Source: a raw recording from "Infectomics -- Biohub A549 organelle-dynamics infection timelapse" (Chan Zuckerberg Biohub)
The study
Live A549 human lung adenocarcinoma cells carrying fluorescent reporters are filmed on Mantis, a combined label-free and light-sheet microscope, with or without virus. With this marker the archive holds 45 Zika fields (MOI 5, five wells) and 9 uninfected control fields (one well).

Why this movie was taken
It is one field of the Zika set (MOI 5, well A3), collected to follow organelles and infection over time; it was not chosen for what it shows. Left panel: fluorescence, green = SEC61B (endoplasmic reticulum), magenta = pAL17 (viral infection reporter). From general knowledge, not the record, such flavivirus sensors are anchored in the ER and move into the nucleus once cut by the viral protease. Right panel: label-free phase of the same field, one plane. 57 frames, 30 min apart, 5 to 33 h after infection (taking the archive's 'hours post perturbation' as the first frame); 0.260 µm per pixel. Nine frames are empty and shown black. Fluorescence is a projection that may not span the cells' whole depth, shown at gamma 0.7 with fixed contrast; bright parts can saturate. Bleaching, drift and focus are uncorrected. Virus was added before filming began.

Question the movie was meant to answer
Do the ER marker, the infection reporter's distribution and cell shape or number change over these hours, and if so when and in which cells?

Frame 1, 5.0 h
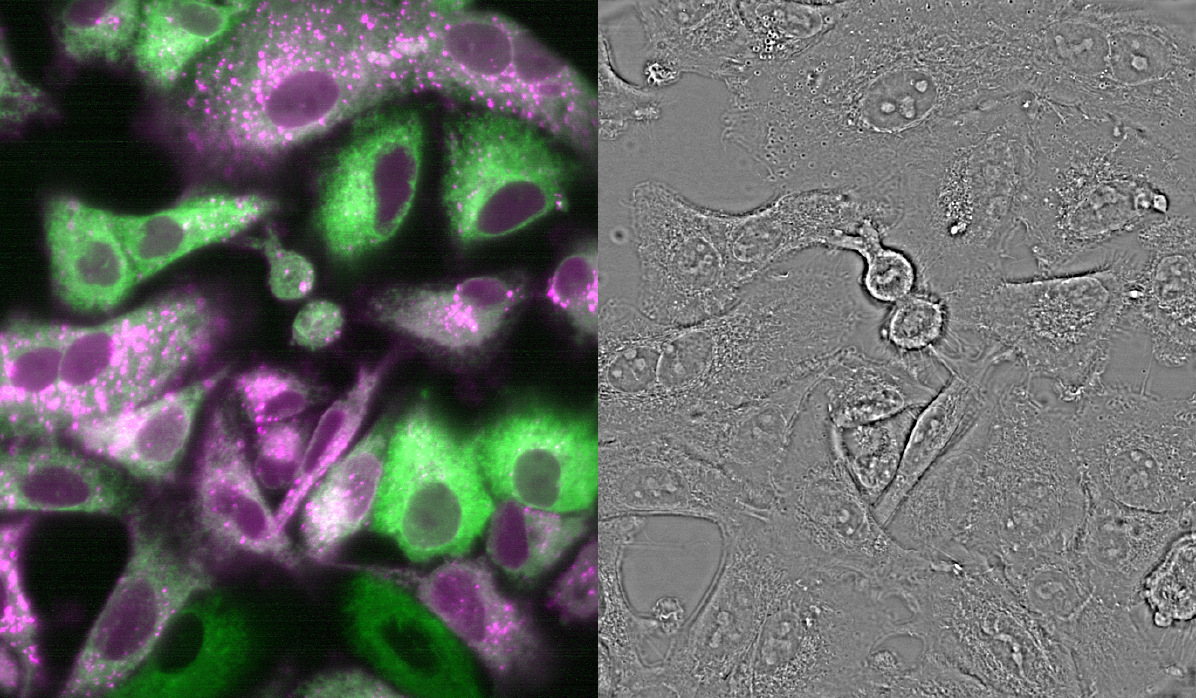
These A549 lung carcinoma cells carry SEC61B, a subunit of the ER's protein-import channel, so the marker outlines the membrane network where secretory and membrane proteins are made. Zika virus is known to translate its polyprotein at this membrane and remodel it into replication compartments. The viral protease NS2B-3 should then cut pAL17, presumably freeing its fluorescent part to enter the nucleus. The movie can therefore test whether reporter relocation, ER reorganisation and cell loss follow one another within single cells.

At 5 h most cells are spread and attached, with clear nucleoli in phase and SEC61B filling the cytoplasm and rimming nuclei, without an obvious collapsed or condensed ER. Expression varies widely: some cells are rich in SEC61B, others are dominated by pAL17, and two low in the field show almost no reporter, so they could not report infection. pAL17 lies largely in cytoplasmic puncta, perhaps lysosomes or aggregates. Many nuclei already contain a diffuse, weaker signal, which may be baseline leakage or out-of-focus light, so it does not yet establish infection. Two neighbouring small, round cells, one still tethered by a process, could be recent daughters or detaching cells; later frames should distinguish these.

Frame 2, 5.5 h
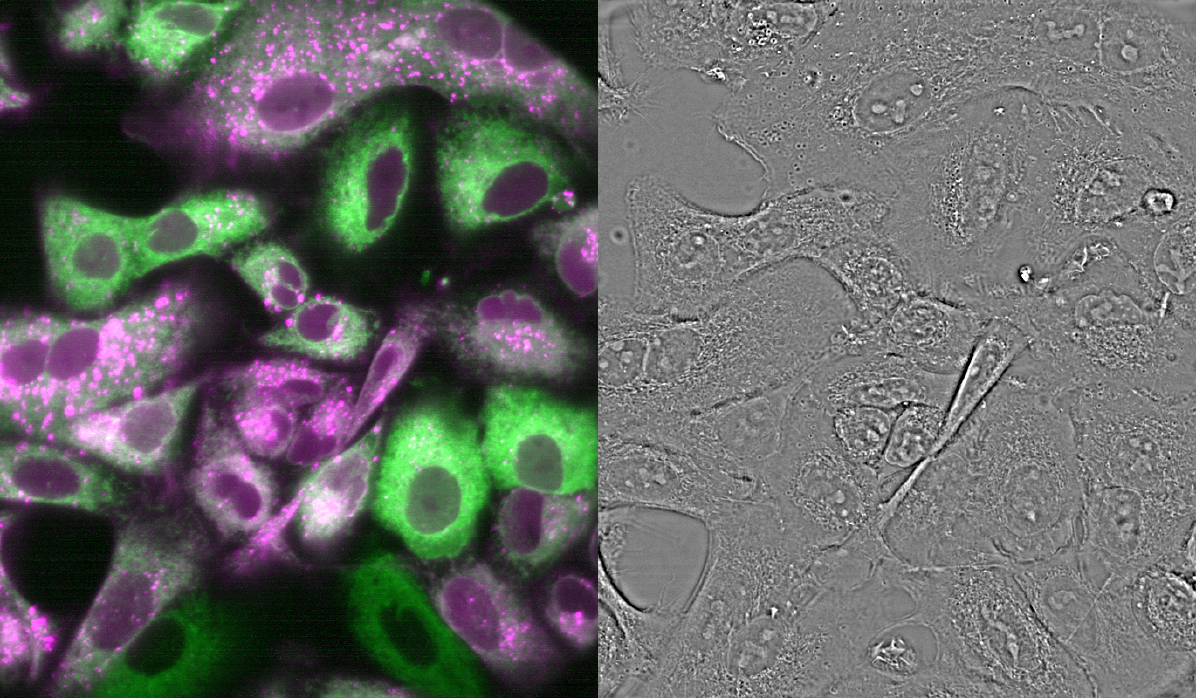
The two small round cells were most likely recent daughters, not dying cells: within 30 min both have flattened and re-spread beside each other, lost their bright phase edge, and now show nuclei ringed by SEC61B. Their ER, spread through the rounded bodies at 5 h without an obvious nuclear gap, has become a cytoplasmic network again, as expected when cells leave mitosis, although the division itself preceded filming. The upper daughter's nucleus looks two-lobed or split and the lower one's is indented, perhaps reflecting imperfect segregation or incomplete reshaping.

Both new nuclei already hold diffuse pAL17. Soluble reporter was probably imported as the envelopes closed, but this alone cannot separate protease-cut reporter from a baseline pool. Elsewhere the spindle-shaped cell has shifted along its neighbours, and one cell's smooth nucleus has become lobed. Most other cells keep their ER layout and pAL17 puncta, so no infection-linked change is evident yet.

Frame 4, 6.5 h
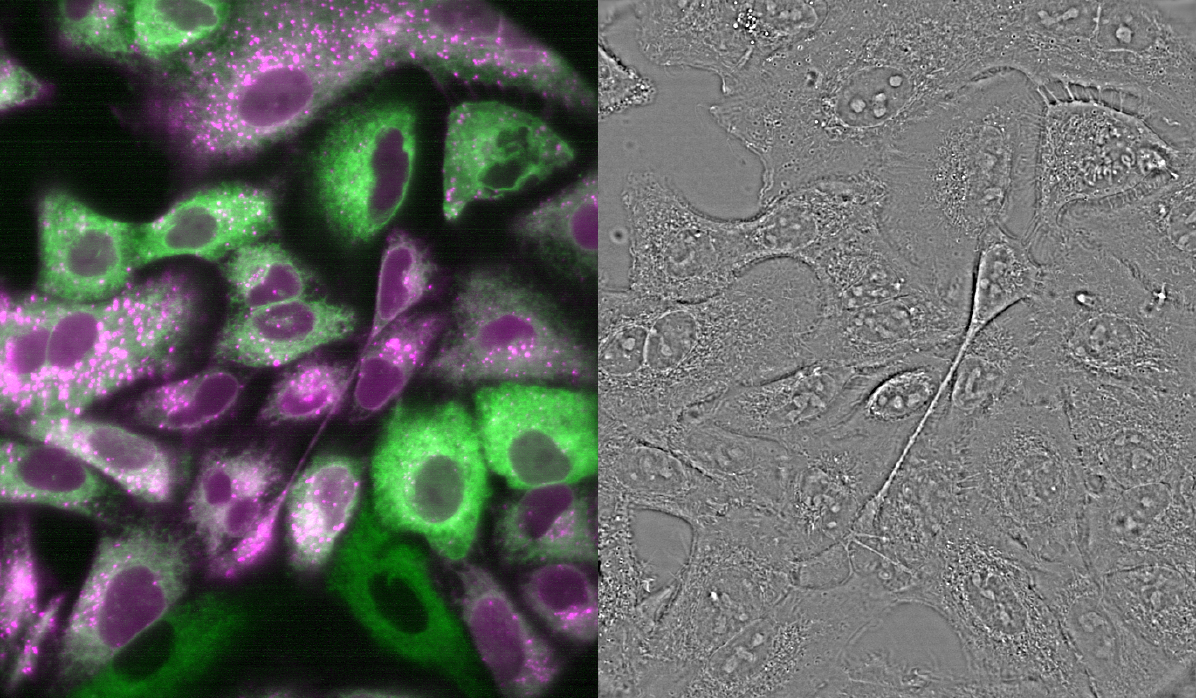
The SEC61B-rich cell at the upper right appears to enter mitosis. At 6.0 h it still had a smooth oval nucleus filled with pAL17; by 6.5 h that pool is gone, an irregular dark area edged by SEC61B replaces it, and phase shows the cell pulling in, leaving retraction fibres. Nuclear-envelope breakdown would explain this, releasing soluble reporter while chromosomes exclude ER. Early death is possible; the coming frames should tell. Loss of the signal suggests it was soluble reporter inside the nucleus, not out-of-focus light, but does not show cleavage.

The spindle-shaped cell migrates forward, its rear still attached and stretched into a thin tail ending in pAL17 puncta. The clustered pAL17-rich cells beneath it have moved apart.

The daughters settle side by side, and the upper one's split nucleus now looks like one notched nucleus, favouring reshaping over missegregation. Elsewhere pAL17 shows no consistent nuclear gain and ER no collapse, so infection remains undetected.

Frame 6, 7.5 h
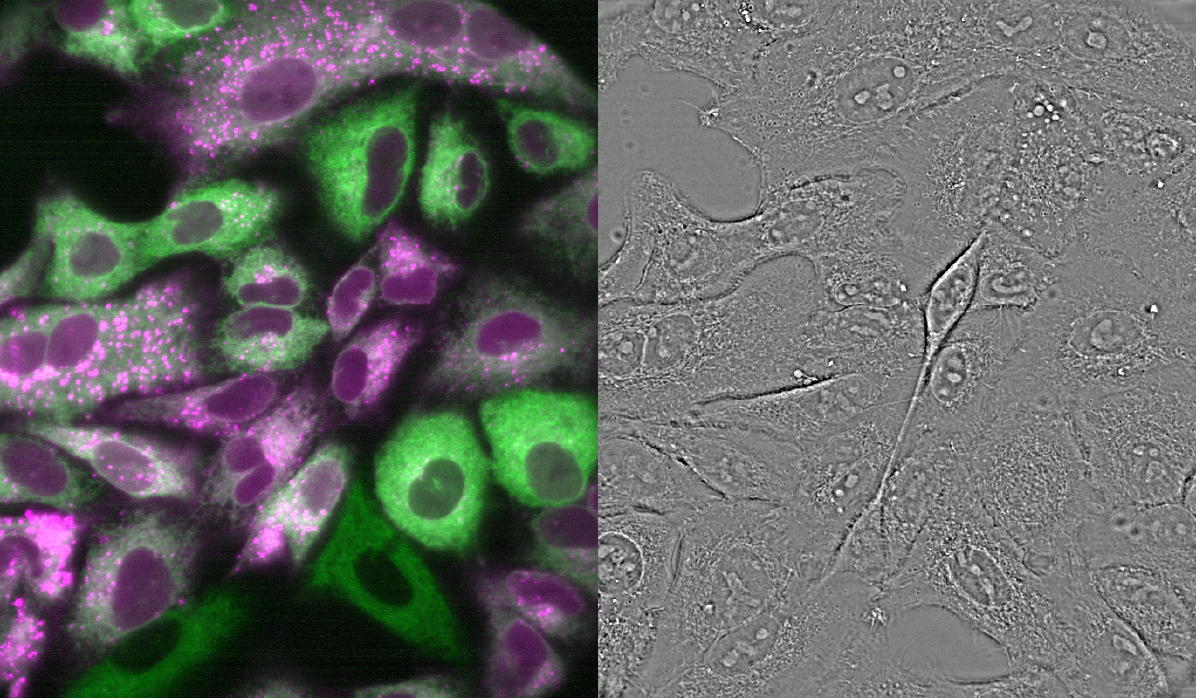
Mitosis is now confirmed in the SEC61B-rich cell at the upper right. By 7.0 h it has become two blebbing bodies joined by a narrow bridge, as in late cytokinesis, when contractile tension probably pushes out blebs at the poles. By 7.5 h two daughters have flattened, each with an ER-rimmed nucleus holding diffuse pAL17. The loss and return of this signal within about an hour fits a soluble pool released at envelope breakdown and reimported afterwards, so nuclear pAL17 here can follow the cell cycle without new infection.

The spindle-shaped cell stops advancing: its body slips sideways and slightly back while its tail stays anchored, and the pAL17-rich neighbour beneath it moves up past it. At the lower left, a cell packed with pAL17 clumps moves into the gap beside it; its reporter is mainly cytoplasmic. A strongly SEC61B-positive cell gains a nuclear cleft, probably an envelope fold. Infection is still not evident.

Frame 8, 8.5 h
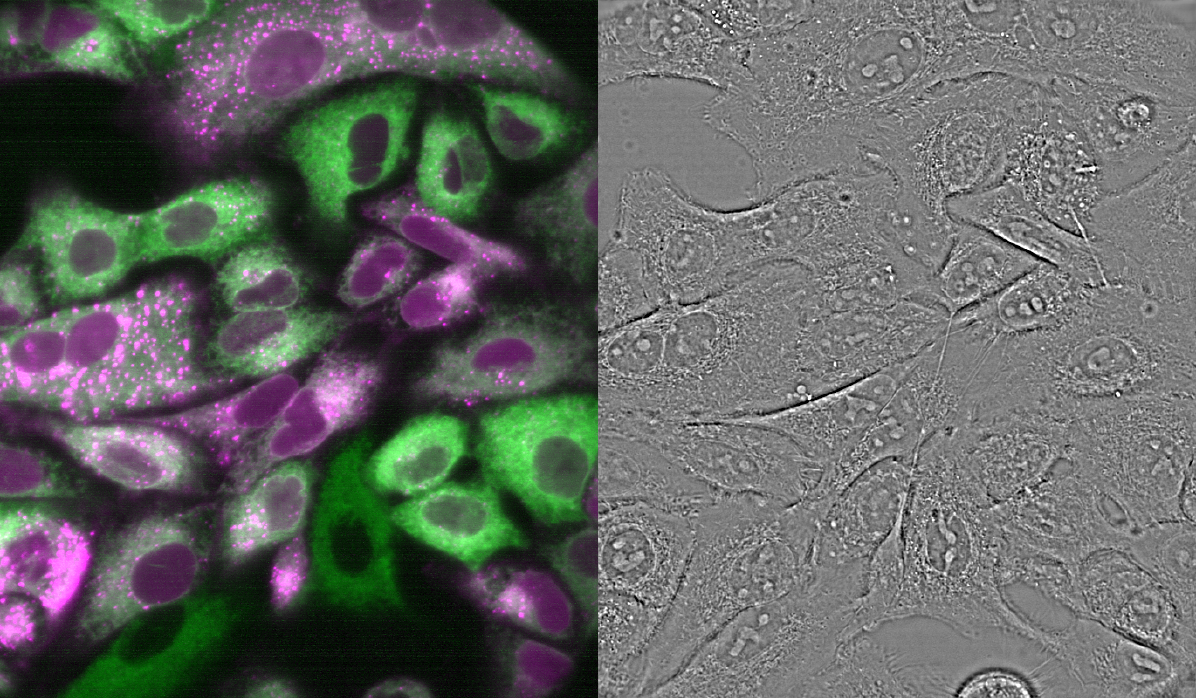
The SEC61B-rich cell with the nuclear cleft completes division. By 8.0 h it has become two rounded, blebbing bodies joined at a narrow waist; by 8.5 h both daughters have flattened and SEC61B rims their nuclei again. I earlier called the cleft probably a simple fold; it may instead have been a late-G2 or prophase invagination, since in other cells dynein pulls the envelope inward near the centrosomes before breakdown. Another SEC61B-rich cell toward the upper right now has a creased nucleus, but creases alone do not predict division. The new daughters' nuclear pAL17 is faint, like their parent's.

The spindle-shaped cell broadens and its nucleus rounds up, probably as new adhesions spread its tension. Its tail thins to a thread, and a pAL17-packed, apparently anucleate body below is perhaps its anchored end. The neighbour above elongates instead. A cell at the lower edge has rounded up, either entering mitosis or detaching. Infection remains undetected.

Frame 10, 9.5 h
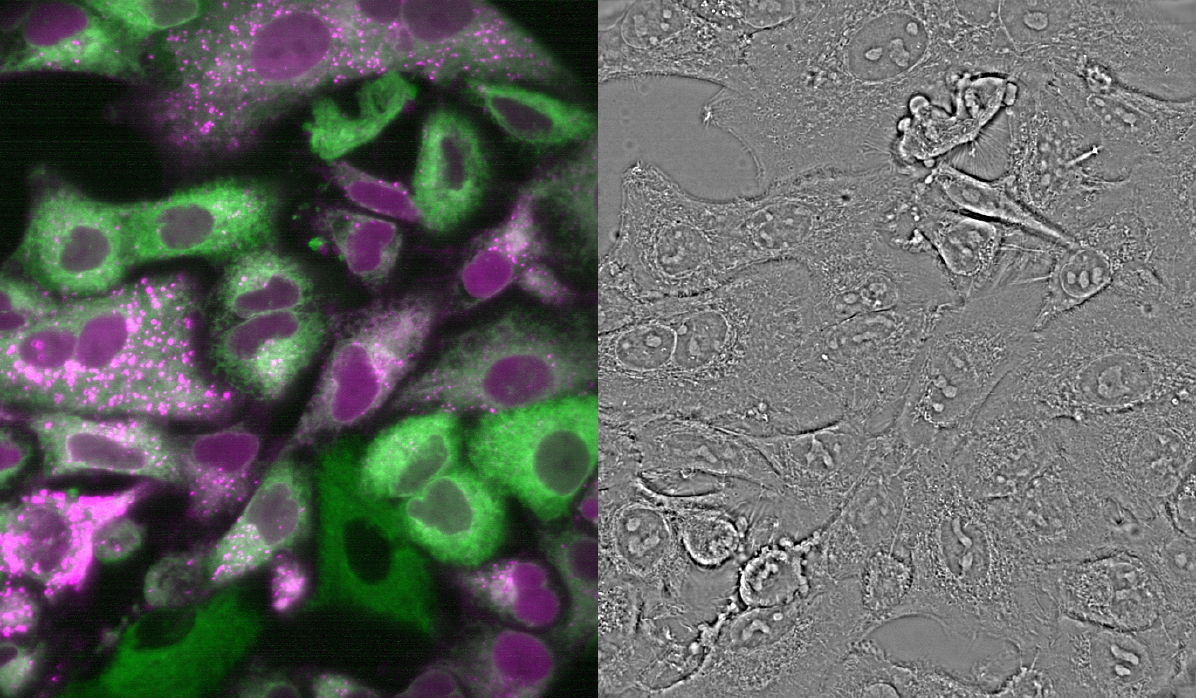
Two more cells are probably dividing. The creased-nucleus, SEC61B-rich cell I flagged at upper right has pulled in to a crumpled, blebbing body with no recognisable nucleus or nuclear pAL17. It resembles the blebbing late cytokinesis seen at 7 h, although apoptosis also blebs, so re-spreading is needed to decide. Neither fate would show infection.

At the lower left, the cell with a large pAL17-filled nucleus has become two adjoining rounded bodies without that nuclear pool, probably daughters around cytokinesis. The rounded lower-edge cell is gone; it may have divided and flattened, though the field edge hides this.

The spindle-shaped cell loses its tail and shortens away from its neighbour, which moves the other way. Its rear adhesion probably released; the anucleate pAL17-packed body stays put.

In the large upper cell and the binucleate cell at the left, nuclear pAL17 has crept from about 0.65 of the surrounding cytoplasmic signal at 5 h to about 0.9. That could be the first protease-cut reporter, but no nucleus yet outshines its cytoplasm. The ER shows no collapse.

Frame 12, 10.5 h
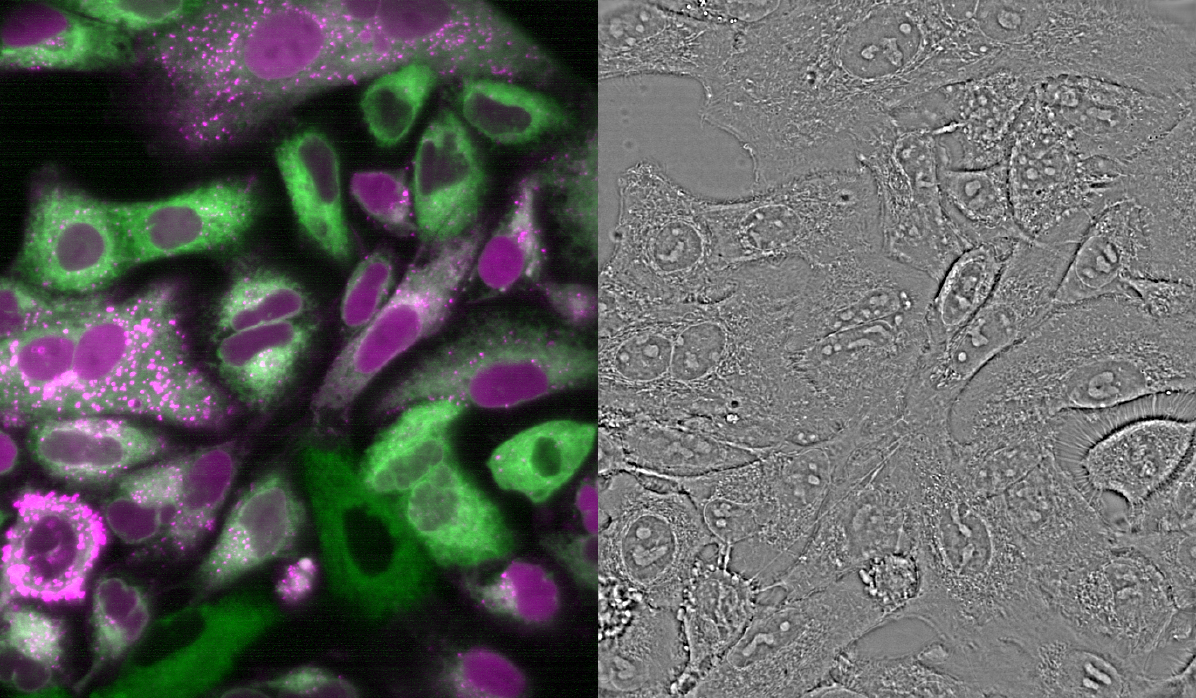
The crumpled SEC61B-rich body at upper right was dividing. By 10.0 h it has become two cells moving apart, one still shedding blebs, and by 10.5 h both are flattened around ER-rimmed nuclei with faint pAL17. At the lower left, the paired bodies also re-spread by 10.0 h and refill their nuclei with reporter, confirming division.

The SEC61B-rich cell at the right edge now probably enters mitosis: its large smooth nucleus, intact at 10.0 h, gives way by 10.5 h to a small dark zone lacking reporter, while the cell retracts and leaves dense fibres anchored to the substrate.

The pAL17-packed cell at lower left withdraws its protrusion and rounds up around a nucleus still visible in phase, so stress or pre-mitotic rounding are both possible.

Reporter balance is beginning to tip toward the nucleus in interphase cells. In the large upper cell, the left binucleate cell and the broad cell right of centre, nuclear pAL17 now equals the cytoplasmic signal, up from about 0.65 at 5 h in the first two. Import of protease-cut reporter would do this, since no envelope breakdown occurs in these cells, but the gain is still small.

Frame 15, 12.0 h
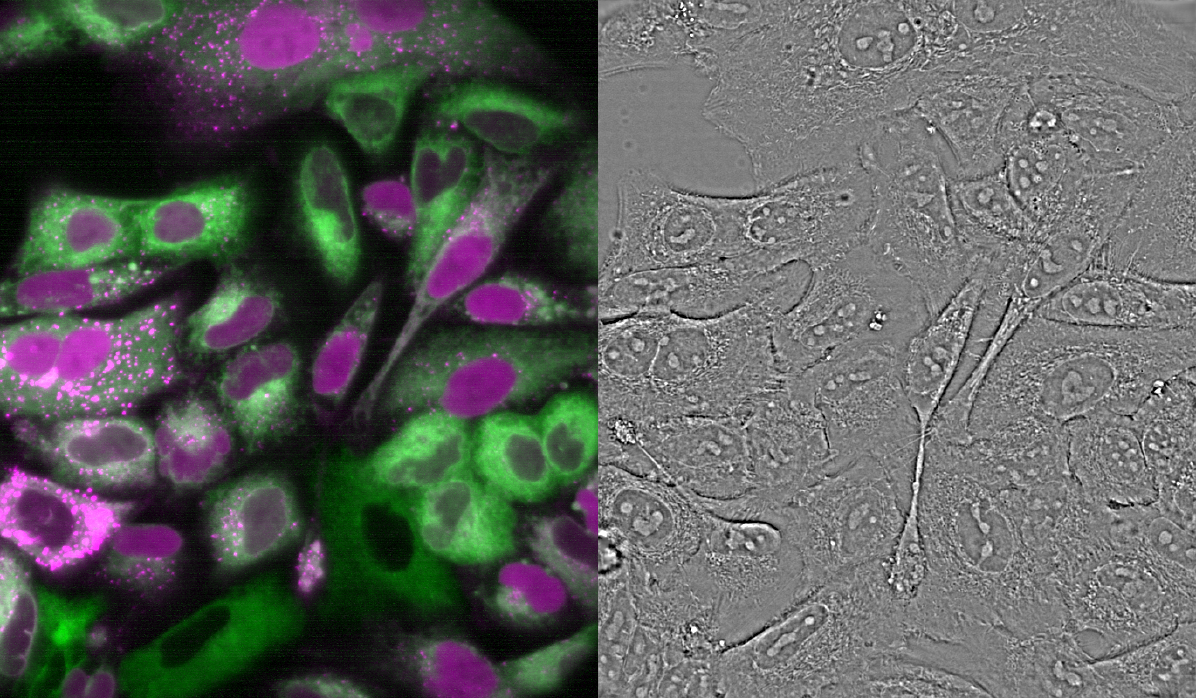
The pAL17 sensor is switching from cytoplasm to nucleus. At 9.5 h no measured nucleus was clearly brighter than its cytoplasm; by 12.0 h about half exceed it by a fifth or more. In the large upper cell the nuclear-to-cytoplasmic ratio has risen from 0.9 to about 1.35, and in the broad cell right of centre from 0.9 to 1.6, without either dividing. Uninfected fields stay near 0.6, so viral protease cutting is the likeliest cause; in other cells a similar ER-anchored sensor starts to move about 8 h after dengue infection [PMC9640912]. The pAL17-packed cell at lower left, which re-spreads with its nucleus intact, keeps reporter out of the nucleus.

The right-edge cell completes division: two bodies by 11.0 h have flattened around ER-rimmed nuclei by 11.5 h.

Phase shows a taut strand joining the spindle-shaped cell to the pAL17-packed body, supporting my first idea that this body anchors the cell's rear.

At lower left, the two probable daughters rotate around each other. One nucleus, already lobed, becomes a crescent around a juxtanuclear ER mass. Zika viroplasms bend nuclei this way [PMC8699624], but incomplete post-mitotic reshaping fits too.

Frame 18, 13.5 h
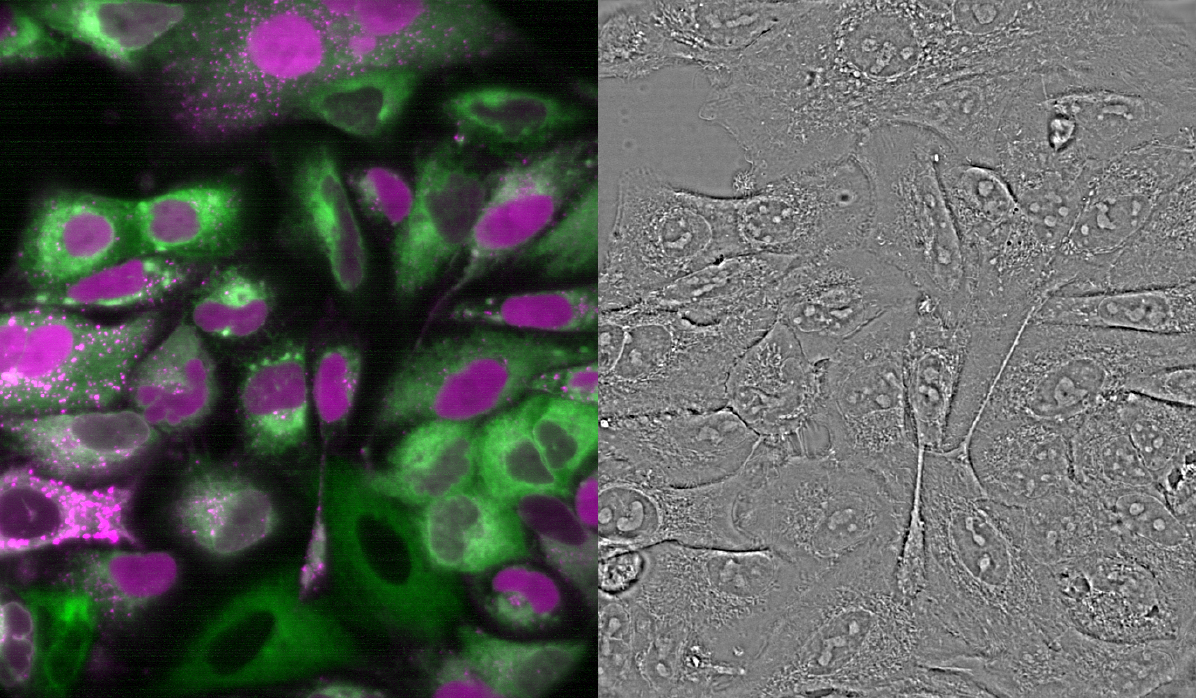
The first ER change worth suspecting as infection appears in two adjacent cells left of the spindle-shaped cell, the daughters seen re-spreading at 5.5 h. In the upper one, SEC61B gathers beside the nucleus, encircles a small pocket at 12.5 h and brightens through 13.5 h as the nucleus bends around it; its lower neighbour keeps a dense ER cap. Both have also switched reporter: since 10.5 h the nuclear-to-cytoplasmic pAL17 ratio has risen from 1.0 to about 2.3 in the upper cell and from 0.9 to 1.5 in the lower. ER mass and nuclear reporter appearing together fit Zika replication, which builds such juxtanuclear compartments in other cells [PMC8699624], though crowding around the centrosome could help shape the ER.

The crescent nucleus becomes more lobed while its ER mass spreads out, weakening my idea of incomplete post-mitotic reshaping. The large upper cell's nucleus is now about twice as bright in pAL17 as at 5 h, whereas the pAL17-packed cell keeps a dark nucleus, so abundant reporter alone does not fill it.

The spindle-shaped cell withdraws its front and shortens toward its anchored rear; its neighbour pulls away, thinning its tail to a thread. No new division is evident.

